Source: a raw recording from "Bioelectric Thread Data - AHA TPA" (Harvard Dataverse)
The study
Fibrin threads seeded with human iPSC-derived cardiomyocytes (WTC-GCaMP6f) and 5% cardiac fibroblasts are meant to carry excitation between pieces of heart tissue. The collection was made to measure their electrical and calcium properties under different fabrication and culture conditions.

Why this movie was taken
It is one of repeated, non-independent trials on one thread, unpaced or paced at 0.5-2 Hz; here 0.5 Hz, in RPMI/B27 (inferred from file names), pacing site logged as "top right". Four panels show one field; channel identities are inferred. Top: voltage-dye camera (di-4-ANEPPS), raw left, -dF/F (0-2%) right; the latter is dominated by motion and vibration and is not a reliable voltage readout. Bottom: GCaMP6f, raw left, dF/F (0-30.5%) right, brighter meaning higher calcium. Change runs black-purple-orange-pale yellow against a running baseline (2 s top, 4 s bottom), lightly smoothed and damped in dim areas. Scale 60 µm per original pixel, enlarged 2x. 409 frames of 20 ms, each averaged from 1 ms frames, cover the whole 8.18 s. Four stimuli: 0.29, 2.29, 4.29 and 6.29 s; a stimulus does not imply a response. Motion is uncorrected, adjacent glow may be scattered light, and use of a contraction blocker is not recorded.

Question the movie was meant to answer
Does calcium in the thread change over the recording, where and when, and how does any change relate in time to the stimuli?

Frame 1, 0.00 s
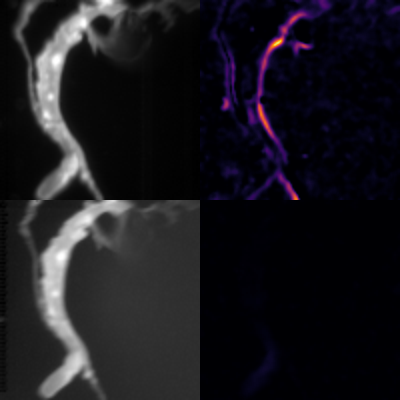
The cardiomyocytes packed along this fibrin thread are at or near diastolic calcium, 0.29 s before the first stimulus. Raw GCaMP6f fluorescence outlines a thick curved cord that ends below in a blunt limb and a thin strand, with a finer filament alongside and a loop near the upper end. This resting glow shows where indicator-bearing cells lie, and the brighter spots are probably denser cell clumps; the fibroblasts cannot be distinguished.

In cardiomyocytes generally, depolarisation opens L-type channels, the entering calcium triggers further release through ryanodine receptors, and the rise drives contraction. SERCA and the sodium-calcium exchanger then clear it. Gap junctions pass the depolarisation from cell to cell, so a calcium wave can follow conduction along a cord. GCaMP6f reports this with some lag. Pacing at 0.5 Hz, logged near the upper right, will test whether this thread captures each stimulus and carries the excitation along its length.

GCaMP6f dF/F is almost zero, with only a faint excess in the lower thread and blunt limb. That may be the tail of an earlier beat or a baseline offset; one frame cannot tell. The strong voltage-dye signal hugs the thread's edges, as movement would produce, so I do not read it as depolarisation.

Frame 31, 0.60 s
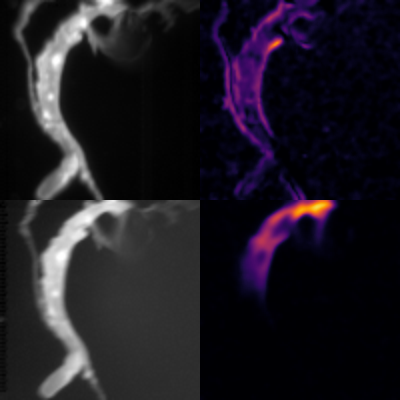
The cardiomyocytes at the upper end of the thread respond first, and a calcium wave then travels down the cord. GCaMP6f dF/F is flat at 0.30 s, just after the stimulus, but raised at the upper right by 0.40 s, on the logged pacing side. By 0.60 s the front has passed the loop and reached mid-cord at a fairly steady pace, while the lower limb and strand remain at baseline. This timing and direction suggest capture, with excitation passing through gap junctions and each newly depolarised region releasing calcium; one beat cannot exclude a coincidental spontaneous one. The upper cells were still brightening at 0.60 s, so their transient may not have peaked.

A bright resting clump in mid-cord shows less relative change, perhaps because its baseline is high or its cells respond weakly. The lower thread's initial faint excess faded before the stimulus, favouring the tail of an earlier beat over a fixed offset.

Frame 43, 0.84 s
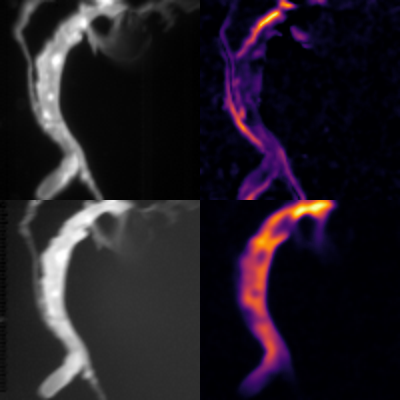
The calcium wave now runs the rest of the cord and enters the blunt limb, so excitation has probably crossed the branch point without block. GCaMP6f dF/F reaches the branch by about 0.76-0.80 s and spreads down the limb by 0.84 s, with no clear pause at the narrowing. The thin strand shows only faint signal at its base, possibly scattered light, and the fine side filament stays dark; either may hold few responsive cells.

The upper cells have levelled off near their maximum since about 0.72 s without visibly declining, while downstream cells are still rising. Release therefore outlasts the wave's transit, and most of the cord is raised together. A second bright resting clump also shows a smaller relative change, strengthening the high-baseline explanation.

Edge signal in the voltage-dye channel switches sides in the upper cord and appears along the limb before its calcium rises. Contraction upstream may be tugging the limb, though vibration could contribute.

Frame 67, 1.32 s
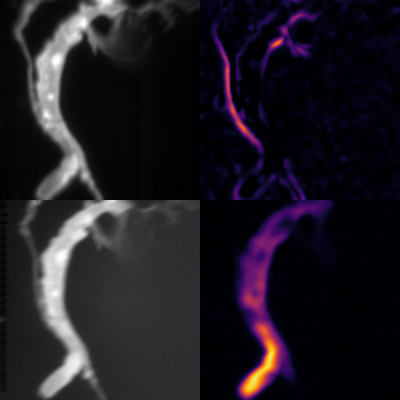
The thread's cardiomyocytes now recover in the order they were activated. GCaMP6f dF/F starts falling in the upper cells between 0.92 and 1.00 s and in mid-cord shortly afterwards. The lower cord and blunt limb keep rising until about 1.16-1.24 s and have only begun to dim by 1.32 s. The limb peaks about 0.4 s after the upper end, slightly less than its activation delay of nearly 0.5 s. Most of the gradient therefore reflects staggered release and clearance rather than calcium flowing down the cord, but the limb's rise to peak is also somewhat quicker. SERCA and sodium-calcium exchange are presumably clearing the calcium, with indicator kinetics stretching the decay.

The limb reaches about the same relative peak as the upper cells, and mid-cord less, so the response does not fade with distance. The thin strand and side filament remain nearly dark.

The voltage-dye signal also filled the limb's interior at 0.84-0.92 s before fading. I earlier put the limb signal down to contraction or vibration, but depolarisation could contribute; this channel cannot settle it.

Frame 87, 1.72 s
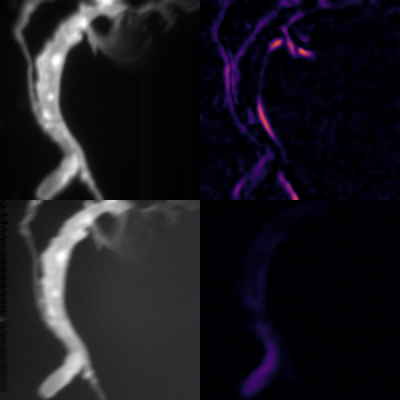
The thread's cardiomyocytes are returning to diastolic calcium, with the blunt limb last to recover. GCaMP6f dF/F in the limb and lower cord falls quickly to about half its peak by roughly 1.5 s, then more slowly, leaving a low residue at 1.72 s. The upper and middle cord are almost at baseline. The limb reaches half-recovery only about 0.37 s after the upper end, although it was activated nearly 0.5 s later, so its calcium transient is about 0.1 s shorter (0.59 against 0.69 s at half height). The late decay has a similar time constant everywhere, 0.22-0.24 s, so the upper cells differ mainly in staying raised longer. SERCA and sodium-calcium exchange presumably drive the fall, but GCaMP6 sensors can themselves decay at only 1-5 per second at 20 °C [PMC5138832], so the shared rate may partly be the indicator's.

No region shows a second rise, so there is no sign of a spontaneous extra beat or re-entry. The late residue sits where the faint excess lay at 0.00 s, strengthening the earlier-beat explanation. With 0.57 s until the next stimulus, most of the cord should be relaxed and ready to fire again.

Voltage-dye signal keeps shifting between thread edges, consistent with relaxation movement or vibration.

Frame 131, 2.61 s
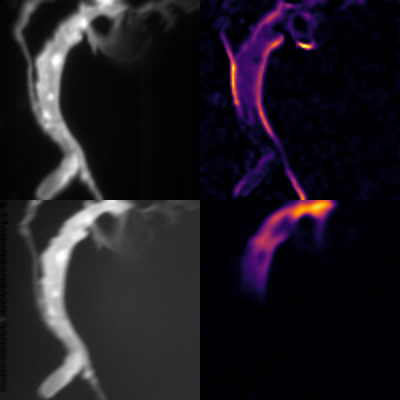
The thread's cardiomyocytes have fired again, and a second calcium wave is running down the cord from its upper end. GCaMP6f dF/F was near baseline by about 2.17 s and essentially flat at 2.31 s. The upper end first lifts at about 2.33 s, 0.04 s after the stimulus and as promptly as in the first beat, and the front is at mid-cord by 2.61 s, 0.32 s after it. This repeated delay and route strengthens the case for capture and gap-junction spread. Unpaced recordings of the same thread support it: each held a single spontaneous wave, which began near the narrowing below mid-cord and ran both ways, unlike the upper-end start here. The lower cord and limb are still diastolic.

The limb's last residue at 2.02 s falls at nearly the same point in the pacing cycle as the faint excess at 0.00 s, so an earlier, similarly timed beat is likely.

Voltage-dye edges kept alternating while calcium was flat, so my attribution of edge signal to contraction or relaxation was too strong; vibration fits better. Its new interior signal around the calcium front could include depolarisation, but motion prevents a firm reading.

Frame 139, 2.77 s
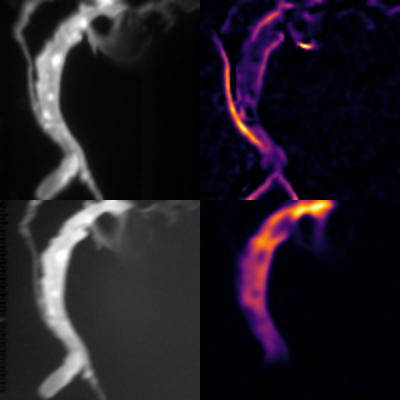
The second calcium wave has moved through the lower cord to the branch point, as each stretch of cardiomyocytes fires and releases its own calcium. GCaMP6f dF/F advances smoothly from mid-cord at 2.61 s to the branch at 2.77 s, 0.48 s after the stimulus and matching the first beat. On the stated scale the visible edge covers a little over 2 mm in 0.16 s, an apparent 1.4 cm/s; if the logged 12 mm field spans one panel, both figures double. That is far too fast for calcium diffusion and fits electrical spread through gap junctions, though it is slow beside the 16 cm/s measured in densely packed, aligned human iPSC-cardiomyocyte strips [PMC10693443]. Sparse coupling, poor alignment or low temperature could explain this. The repeated timing also suggests that conduction had recovered fully between beats.

Mid-cord cells keep brightening behind the front, while the upper cells gain little and are probably near peak. The limb and thin strand remain at baseline.

A diffuse voltage-dye signal inside the lower cord advances with the calcium front, strengthening the possibility of some depolarisation. However, similar faint signal came and went in the still-diastolic limb, so motion remains a serious alternative.

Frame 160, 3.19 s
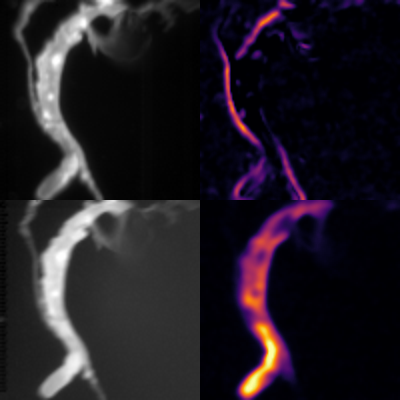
The second wave has entered the blunt limb, and the cardiomyocytes upstream are already recovering. GCaMP6f dF/F appears in the limb at about 2.85 s, 0.56 s after the stimulus, as in the first beat. The upper cells begin to fall around 2.97 s and mid-cord after about 3.05 s, while the lower cord and limb reach near-peak by 3.13-3.19 s. The brightest region has therefore shifted to the far end because each stretch releases and clears calcium on its own delayed schedule. The limb again matches the upper cells' peak, so transmission past the branch looks reliable over two beats. The thin strand shows only a faint glow at its base.

Interior voltage-dye signal fills the limb at 2.85-2.91 s, the same phase as in beat one, then breaks up by 3.05 s, while the mid-cord interior clears by 3.13 s. This repeat favours some depolarisation, but beat-locked movement would repeat too, and the limb's brief signal cannot be read as action-potential duration.

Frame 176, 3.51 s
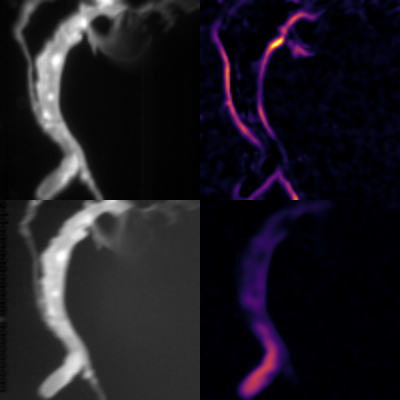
The thread's cardiomyocytes are clearing the second beat's calcium, again from the upper end downward. GCaMP6f dF/F in the limb holds near its peak until about 3.25 s, then falls steadily to roughly half by 3.51 s, 1.22 s after the stimulus and almost the same phase as in beat one. The upper end passed half its peak nearly 0.4 s earlier and the upper cord is now only slightly above baseline. Because the limb fired almost 0.5 s after the upper end, its transient is again about 0.1 s shorter. The repeat suggests a regional difference in how long calcium stays raised, on top of the activation delay. SERCA and sodium-calcium exchange are the likely clearing agents; nothing suggests slowed removal or an extra beat.

The faint glow at the thin strand's base fades along with the adjacent cord and limb, favouring scattered light over an independent response.

Interior voltage-dye signal lingers faintly in the limb until about 3.25 s. The edge signal then swaps sides within tenths of a second while calcium declines smoothly, which fits vibration better than relaxation.

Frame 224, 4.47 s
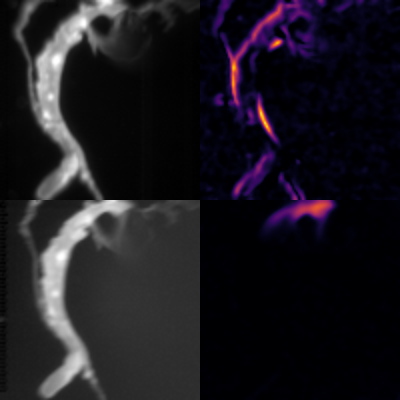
The thread's cardiomyocytes have finished the second beat's recovery and begun a third, again from the upper end. GCaMP6f dF/F fades smoothly; only a trace remains in the lower cord and limb at 3.99 s, and it has essentially gone by 4.15 s. The whole thread is still diastolic at 4.31 s, just after the third stimulus. By 4.47 s, 0.18 s after that stimulus, the upper cells are strongly raised and the front is just past the loop, as at the same delay in beat two. Three upper-end responses at matching delays make one-to-one capture by the pacing site much likelier than independent spontaneous firing, and the flat interval shows the cells had time to clear their calcium.

Faint signal also outlines the loop's outer arm, from responsive cells there or scattered light.

Interior voltage-dye signal recurs in the limb at 3.67, 3.99 and 4.47 s without a calcium rise there, so movement or vibration can produce it and the limb is a poor place to read depolarisation. The interior of the lower cord stays comparatively quiet over the same diastole, so the pulses that accompany calcium there are harder to dismiss as movement.

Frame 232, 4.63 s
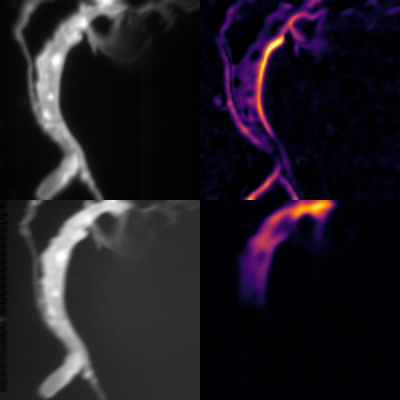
The third calcium wave is travelling down the upper half of the thread as successive stretches of cardiomyocytes fire and release calcium. GCaMP6f dF/F advances without a visible pause from just past the loop to mid-cord at 4.63 s, 0.34 s after the stimulus and close to the position at this delay in beat two. The front covers roughly 2.4 mm in 0.16 s, an apparent 1.5 cm/s on the stated scale. This is similar to the lower cord in beat two, so gap-junction coupling probably supports comparable conduction along both halves.

Upper cells keep brightening behind the front, since release outlasts its passage. The bright resting clump again shows a smaller relative change than its neighbours. The lower cord and limb remain diastolic.

Interior voltage-dye signal appears in mid-cord around the calcium front and may include depolarisation. However, edge signal also shifts along the still-diastolic limb and strand at nearly the same time, so shared movement or vibration clearly contributes.

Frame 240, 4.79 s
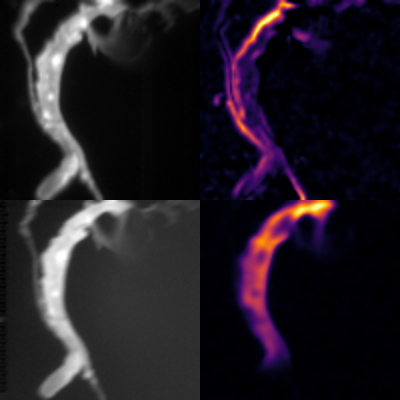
The third calcium wave has run through the lower cord and reached the branch point as cardiomyocytes there fire in turn. GCaMP6f dF/F advances without a visible pause from mid-cord to the branch at 4.79 s, 0.50 s after the stimulus and close to beat two's 0.48 s. The front covers roughly 2.2 mm in 0.16 s, again about 1.4 cm/s on the stated scale, so conduction appears stable over three paced beats. The signal only touches the limb's base, and the rest of the limb and thin strand remain diastolic.

Mid-cord cells brighten strongly behind the front, whereas the upper cells gain little and are probably near peak. Two bright resting clumps again show as dim spots. They are bright in the voltage-dye camera as well, which favours dense, thick or dye-retaining material with a high baseline over raised resting calcium alone, though their cells may also respond weakly.

Interior voltage-dye signal spreads down the lower cord and into the limb by 4.77 s, just ahead of calcium there. Depolarisation could contribute, but the edge signal swaps sides within about 0.06 s, so movement or vibration remains a serious alternative.

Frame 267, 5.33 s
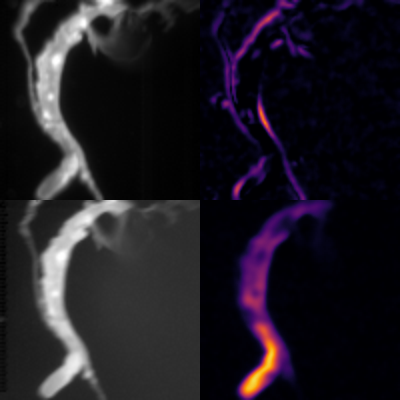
The third beat has crossed the branch into the blunt limb, and recovery is again following down the cord. GCaMP6f dF/F is clearly raised in the limb by 4.89 s, 0.60 s after the stimulus. The upper cells start to fall by about 4.97 s and mid-cord by 5.15 s, while the branch and limb peak around 5.15-5.25 s and are just dimming at 5.33 s. This matches beat one at the same delay, so three stimuli have each produced a full-length response with no sign of block at the branch.

The lower cord now stands out sharply from mid-cord, probably because its cells fired later and also reach a larger relative peak. The thin strand's base only echoes its neighbours faintly.

Interior voltage-dye signal fills the limb at 4.89-4.97 s, as in earlier beats. However, it leaves part of the lower cord while persisting upstream in mid-cord, the reverse of repolarisation in activation order, so movement or vibration still distorts it.

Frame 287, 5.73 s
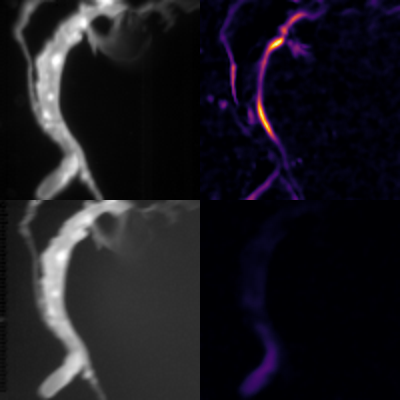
The thread's cardiomyocytes are completing recovery from the third beat, with calcium clearing from the upper end downward as before. GCaMP6f dF/F in the limb falls to roughly half its peak by about 5.5 s, 1.2 s after the stimulus, then more slowly. By 5.73 s the upper and middle cord are almost diastolic, while a low residue remains in the lower cord and limb, much as at this delay in beat one. The limb's half-recovery again trails the upper end by slightly less than its activation delay, so late firing explains most of the gradient, and a longer transient in the upper cells narrows it. Three matching declines give no sign of slowing SERCA or exchanger removal, and no second rise suggests an extra beat.

The voltage-dye edge pattern swaps sides and returns about every 0.26 s, nearly repeating between 5.33 and 5.59 s and again between 5.47 and 5.73 s, while calcium falls smoothly. The nearly calcium-silent side filament takes part, and unpaced recordings of this thread show a similar 0.28 s rhythm while its calcium is silent. Vibration therefore probably dominates over twitch or voltage here.

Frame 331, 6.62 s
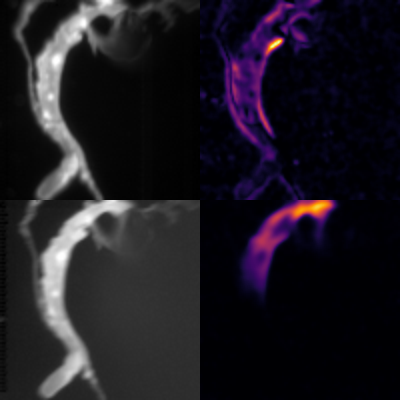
The thread's cardiomyocytes have cleared the third beat's calcium and begun a fourth, again from the upper end. GCaMP6f dF/F fades to a trace in the lower cord and limb by 6.03 s and is flat by about 6.32 s, just after the stimulus. The upper cells are raised by 6.48 s, and the front reaches mid-cord by 6.62 s, 0.33 s after the stimulus and close to earlier beats. It covers roughly 2 mm in 0.14 s, still about 1.5 cm/s on the stated scale. Four matched delays strongly favour one-to-one capture, with conduction recovered between beats. The lower cord and limb remain diastolic.

The voltage-dye signal stays mostly on the cord's inner edge from 5.73 to 6.48 s, but a weaker ripple with a period near 0.26 s persists on top of it. Vibration therefore continues, over a slower shift that may be the thread relaxing or a drifting baseline. At 6.62 s interior signal appears through the upper and middle cord, slightly beyond the calcium front; depolarisation may contribute, but simultaneous edge shifts mean movement does too.

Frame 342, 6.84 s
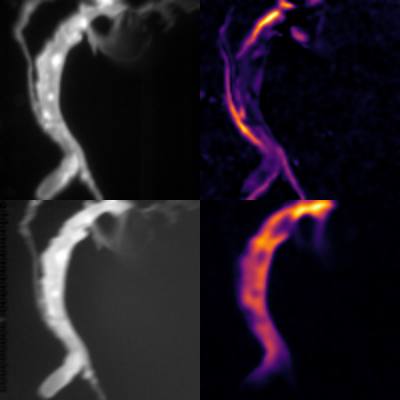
The fourth calcium wave has run through the lower cord and is just entering the blunt limb, as each stretch of cardiomyocytes fires and releases its own calcium. GCaMP6f dF/F advances from mid-cord to the branch by about 6.80 s and into the limb's base by 6.84 s, 0.55 s after the stimulus, as in beats one and two. The front covers roughly 3 mm in 0.22 s, again near 1.4 cm/s on the stated scale, so coupling probably remains stable and the branch still adds no visible delay. Around 6.66-6.70 s the front leads along the cord's inner curve, perhaps because that path is shorter.

Mid-cord cells brighten strongly behind the front, around the same two weakly responding clumps, while upper cells gain little and approach their peak. The thin strand shows only faint glow at its base.

Interior voltage-dye signal in the limb returns at 6.80-6.84 s, close to calcium arrival, but the upper cord's edge signal switches sides within about 0.04-0.08 s, so motion still prevents reading it as depolarisation.

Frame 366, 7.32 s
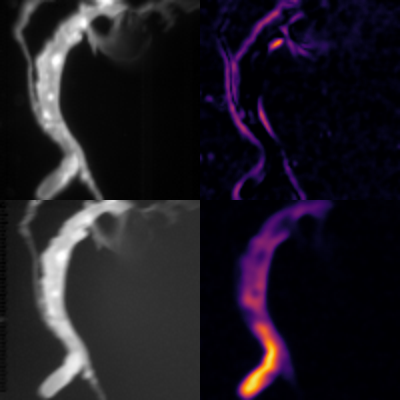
The fourth beat has reached the end of the blunt limb, and the thread's cardiomyocytes are recovering behind it. GCaMP6f dF/F is raised along the limb by 6.92 s. The upper cells begin to fall by 7.00 s, and mid-cord follows from about 7.08 s. The lower cord and limb peak around 7.16-7.24 s and have barely dimmed by 7.32 s, 1.03 s after the stimulus, as at this delay in beat one. All four stimuli have therefore been followed by a full-length response, with no sign of block at the branch or weakening at the far end. SERCA and exchanger removal probably now outpaces release upstream, while the later-firing limb is only just turning over. The thin strand still shows only a faint glow at its base.

Interior voltage-dye signal clears from mid-cord, then the lower cord, and finally the limb by about 7.16-7.24 s. Unlike beat three, this follows activation order and could include repolarisation, but stronger edge signal, shared by the nearly calcium-silent side filament, means movement still contributes.

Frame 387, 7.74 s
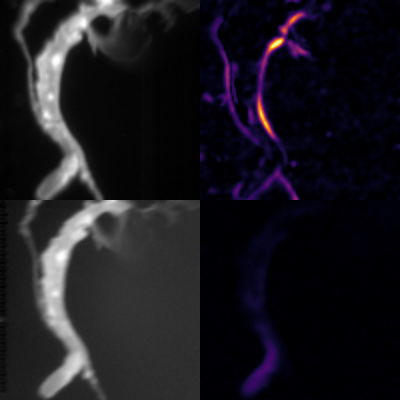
The thread's cardiomyocytes are clearing the fourth beat's calcium from the upper end downward, and the blunt limb is again last. GCaMP6f dF/F in the limb falls quickly, passing half its peak at about 7.5 s, 1.2 s after the stimulus, and then more slowly. By 7.74 s the upper and middle cord are almost diastolic, while a low residue remains in the limb and the adjacent lower cord, much as at this delay in beats one and three. Four closely similar declines suggest that SERCA and exchanger removal keeps pace with 0.5 Hz pacing. No region shows a second rise, so there is no sign of an extra beat or re-entry.

The voltage-dye edge signal swaps sides while calcium falls smoothly, and its pattern at 7.46 s largely returns at 7.74 s. The match between 7.32 and 7.60 s is weak, so the rhythm re-emerges only as the beat ends. Vibration remains the best explanation, with some relaxation movement probably mixed in earlier.

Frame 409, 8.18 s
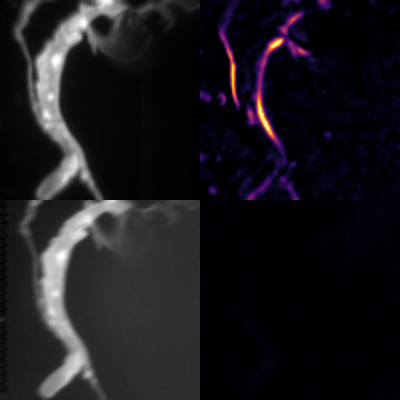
The thread's cardiomyocytes have finished clearing the fourth beat's calcium, and the cord ends the recording at or near diastole, 0.11 s before a next 2 s stimulus would fall. GCaMP6f dF/F in the lower cord and blunt limb fades smoothly to a trace by about 8.04 s and is almost gone at 8.18 s, with no second rise; the running baseline makes such small residues uncertain. The trace near 8.0 s has the same place and pacing phase as the faint excess at 0.00 s, again favouring an earlier, similarly timed beat.

Across the movie, four stimuli were each followed by one wave from the upper end to the limb. A single pacing rate could not alone exclude matched spontaneous firing. Other trials on the same thread make that very unlikely: unpaced, it fired only once in 8 s and from below mid-cord, while at 1 and 1.6 Hz the upper end followed every stimulus. One-to-one capture with gap-junction conduction is therefore the clear best explanation.

Voltage-dye edge patterns still nearly repeat every 0.28-0.30 s while calcium settles, strengthening the case for vibration.

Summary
Cardiomyocytes seeded along this fibrin thread behaved as a coupled cable. Each beat began at the upper end, near the logged pacing site, and ran down the cord past the branch into the blunt limb. After stimuli at 0.29, 2.29, 4.29 and 6.29 s, GCaMP6f signal began rising at the upper end within about 0.05 s. It reached mid-cord by about 0.33 s, the branch by about 0.5 s and the limb by 0.55-0.6 s. The apparent speed, about 1.3-1.5 cm/s on the stated scale (double if the logged 12 mm field spans one panel), is slow for engineered heart tissue but far too fast for calcium diffusion. It fits depolarisation spreading through gap junctions, with each stretch releasing its own calcium. Upper cells began recovering 0.6-0.7 s after each stimulus. The limb peaked near 0.9 s, fell to half by about 1.2 s and kept only a trace at 1.7 s, presumably through SERCA and sodium-calcium exchange, with indicator unbinding shaping the decay. Transients lasted about 0.69 s at half height in the upper cells and 0.59 s in the limb. No extra beat, block or progressive weakening appeared. The voltage-dye edges were dominated by movement and vibration. A weaker interior signal did travel with each calcium wave, and in unpaced recordings it travelled in the spontaneous wave's different order, so it probably includes some depolarisation but remains unproven.

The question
The movie answers clearly that calcium changes, and where and when: four transients, each spreading from the upper end to the limb. The thread is essentially diastolic at 2.31, 4.31 and 6.32 s, just after stimuli. The upper end is raised at 0.40, 2.47, 4.47 and 6.48 s, and the front lies at almost the same mid-cord position at 2.61 and 6.62 s. Recovery is nearly complete at 8.18 s. The faint residue at 0.00 s suggests an earlier, similarly timed beat. Matched delays within this movie favour one-to-one capture but cannot alone exclude a matching spontaneous rhythm. Other trials on the same thread nearly settle it: two unpaced recordings each show one spontaneous wave in 8 s, starting below mid-cord and running both ways, and the upper end follows every stimulus at 1 and 1.6 Hz.

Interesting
1. Bright resting clumps in mid-cord show smaller relative calcium changes in every beat. They are bright in the voltage-dye camera too, so dense, thick or dye-retaining material could dilute dF/F; weakly responding cells remain possible. The pattern is firm, the cause uncertain. A ratiometric calcium dye and high-resolution imaging with viability staining would separate these.

2. The thin strand and side filament stay nearly calcium-silent beside an active cord. In the 1.6 Hz trial one spot on the side filament brightens slowly, out of step with the paced waves, so at least some living, uncoupled indicator-bearing cells may sit there; the rest may be bare fibrin or fibroblasts. I am fairly sure of the weak signal, not of the cause. Troponin, vimentin and connexin-43 staining, plus local stimulation of the strand, would test this.

3. Calcium stays raised about 0.1 s longer in the upper cells than in the limb, although the late decay rates are alike. In unpaced beats the upper end fires last yet still has the longer transient, so this looks regional rather than set by activation order. Longer action potentials or more out-of-focus depth at the upper end could explain it. Confidence is moderate. Motion-corrected action-potential mapping and pacing from the limb would test it. Limb pacing would also show whether the front's lead along the inner curve and its undelayed crossing of the branch persist in reverse.

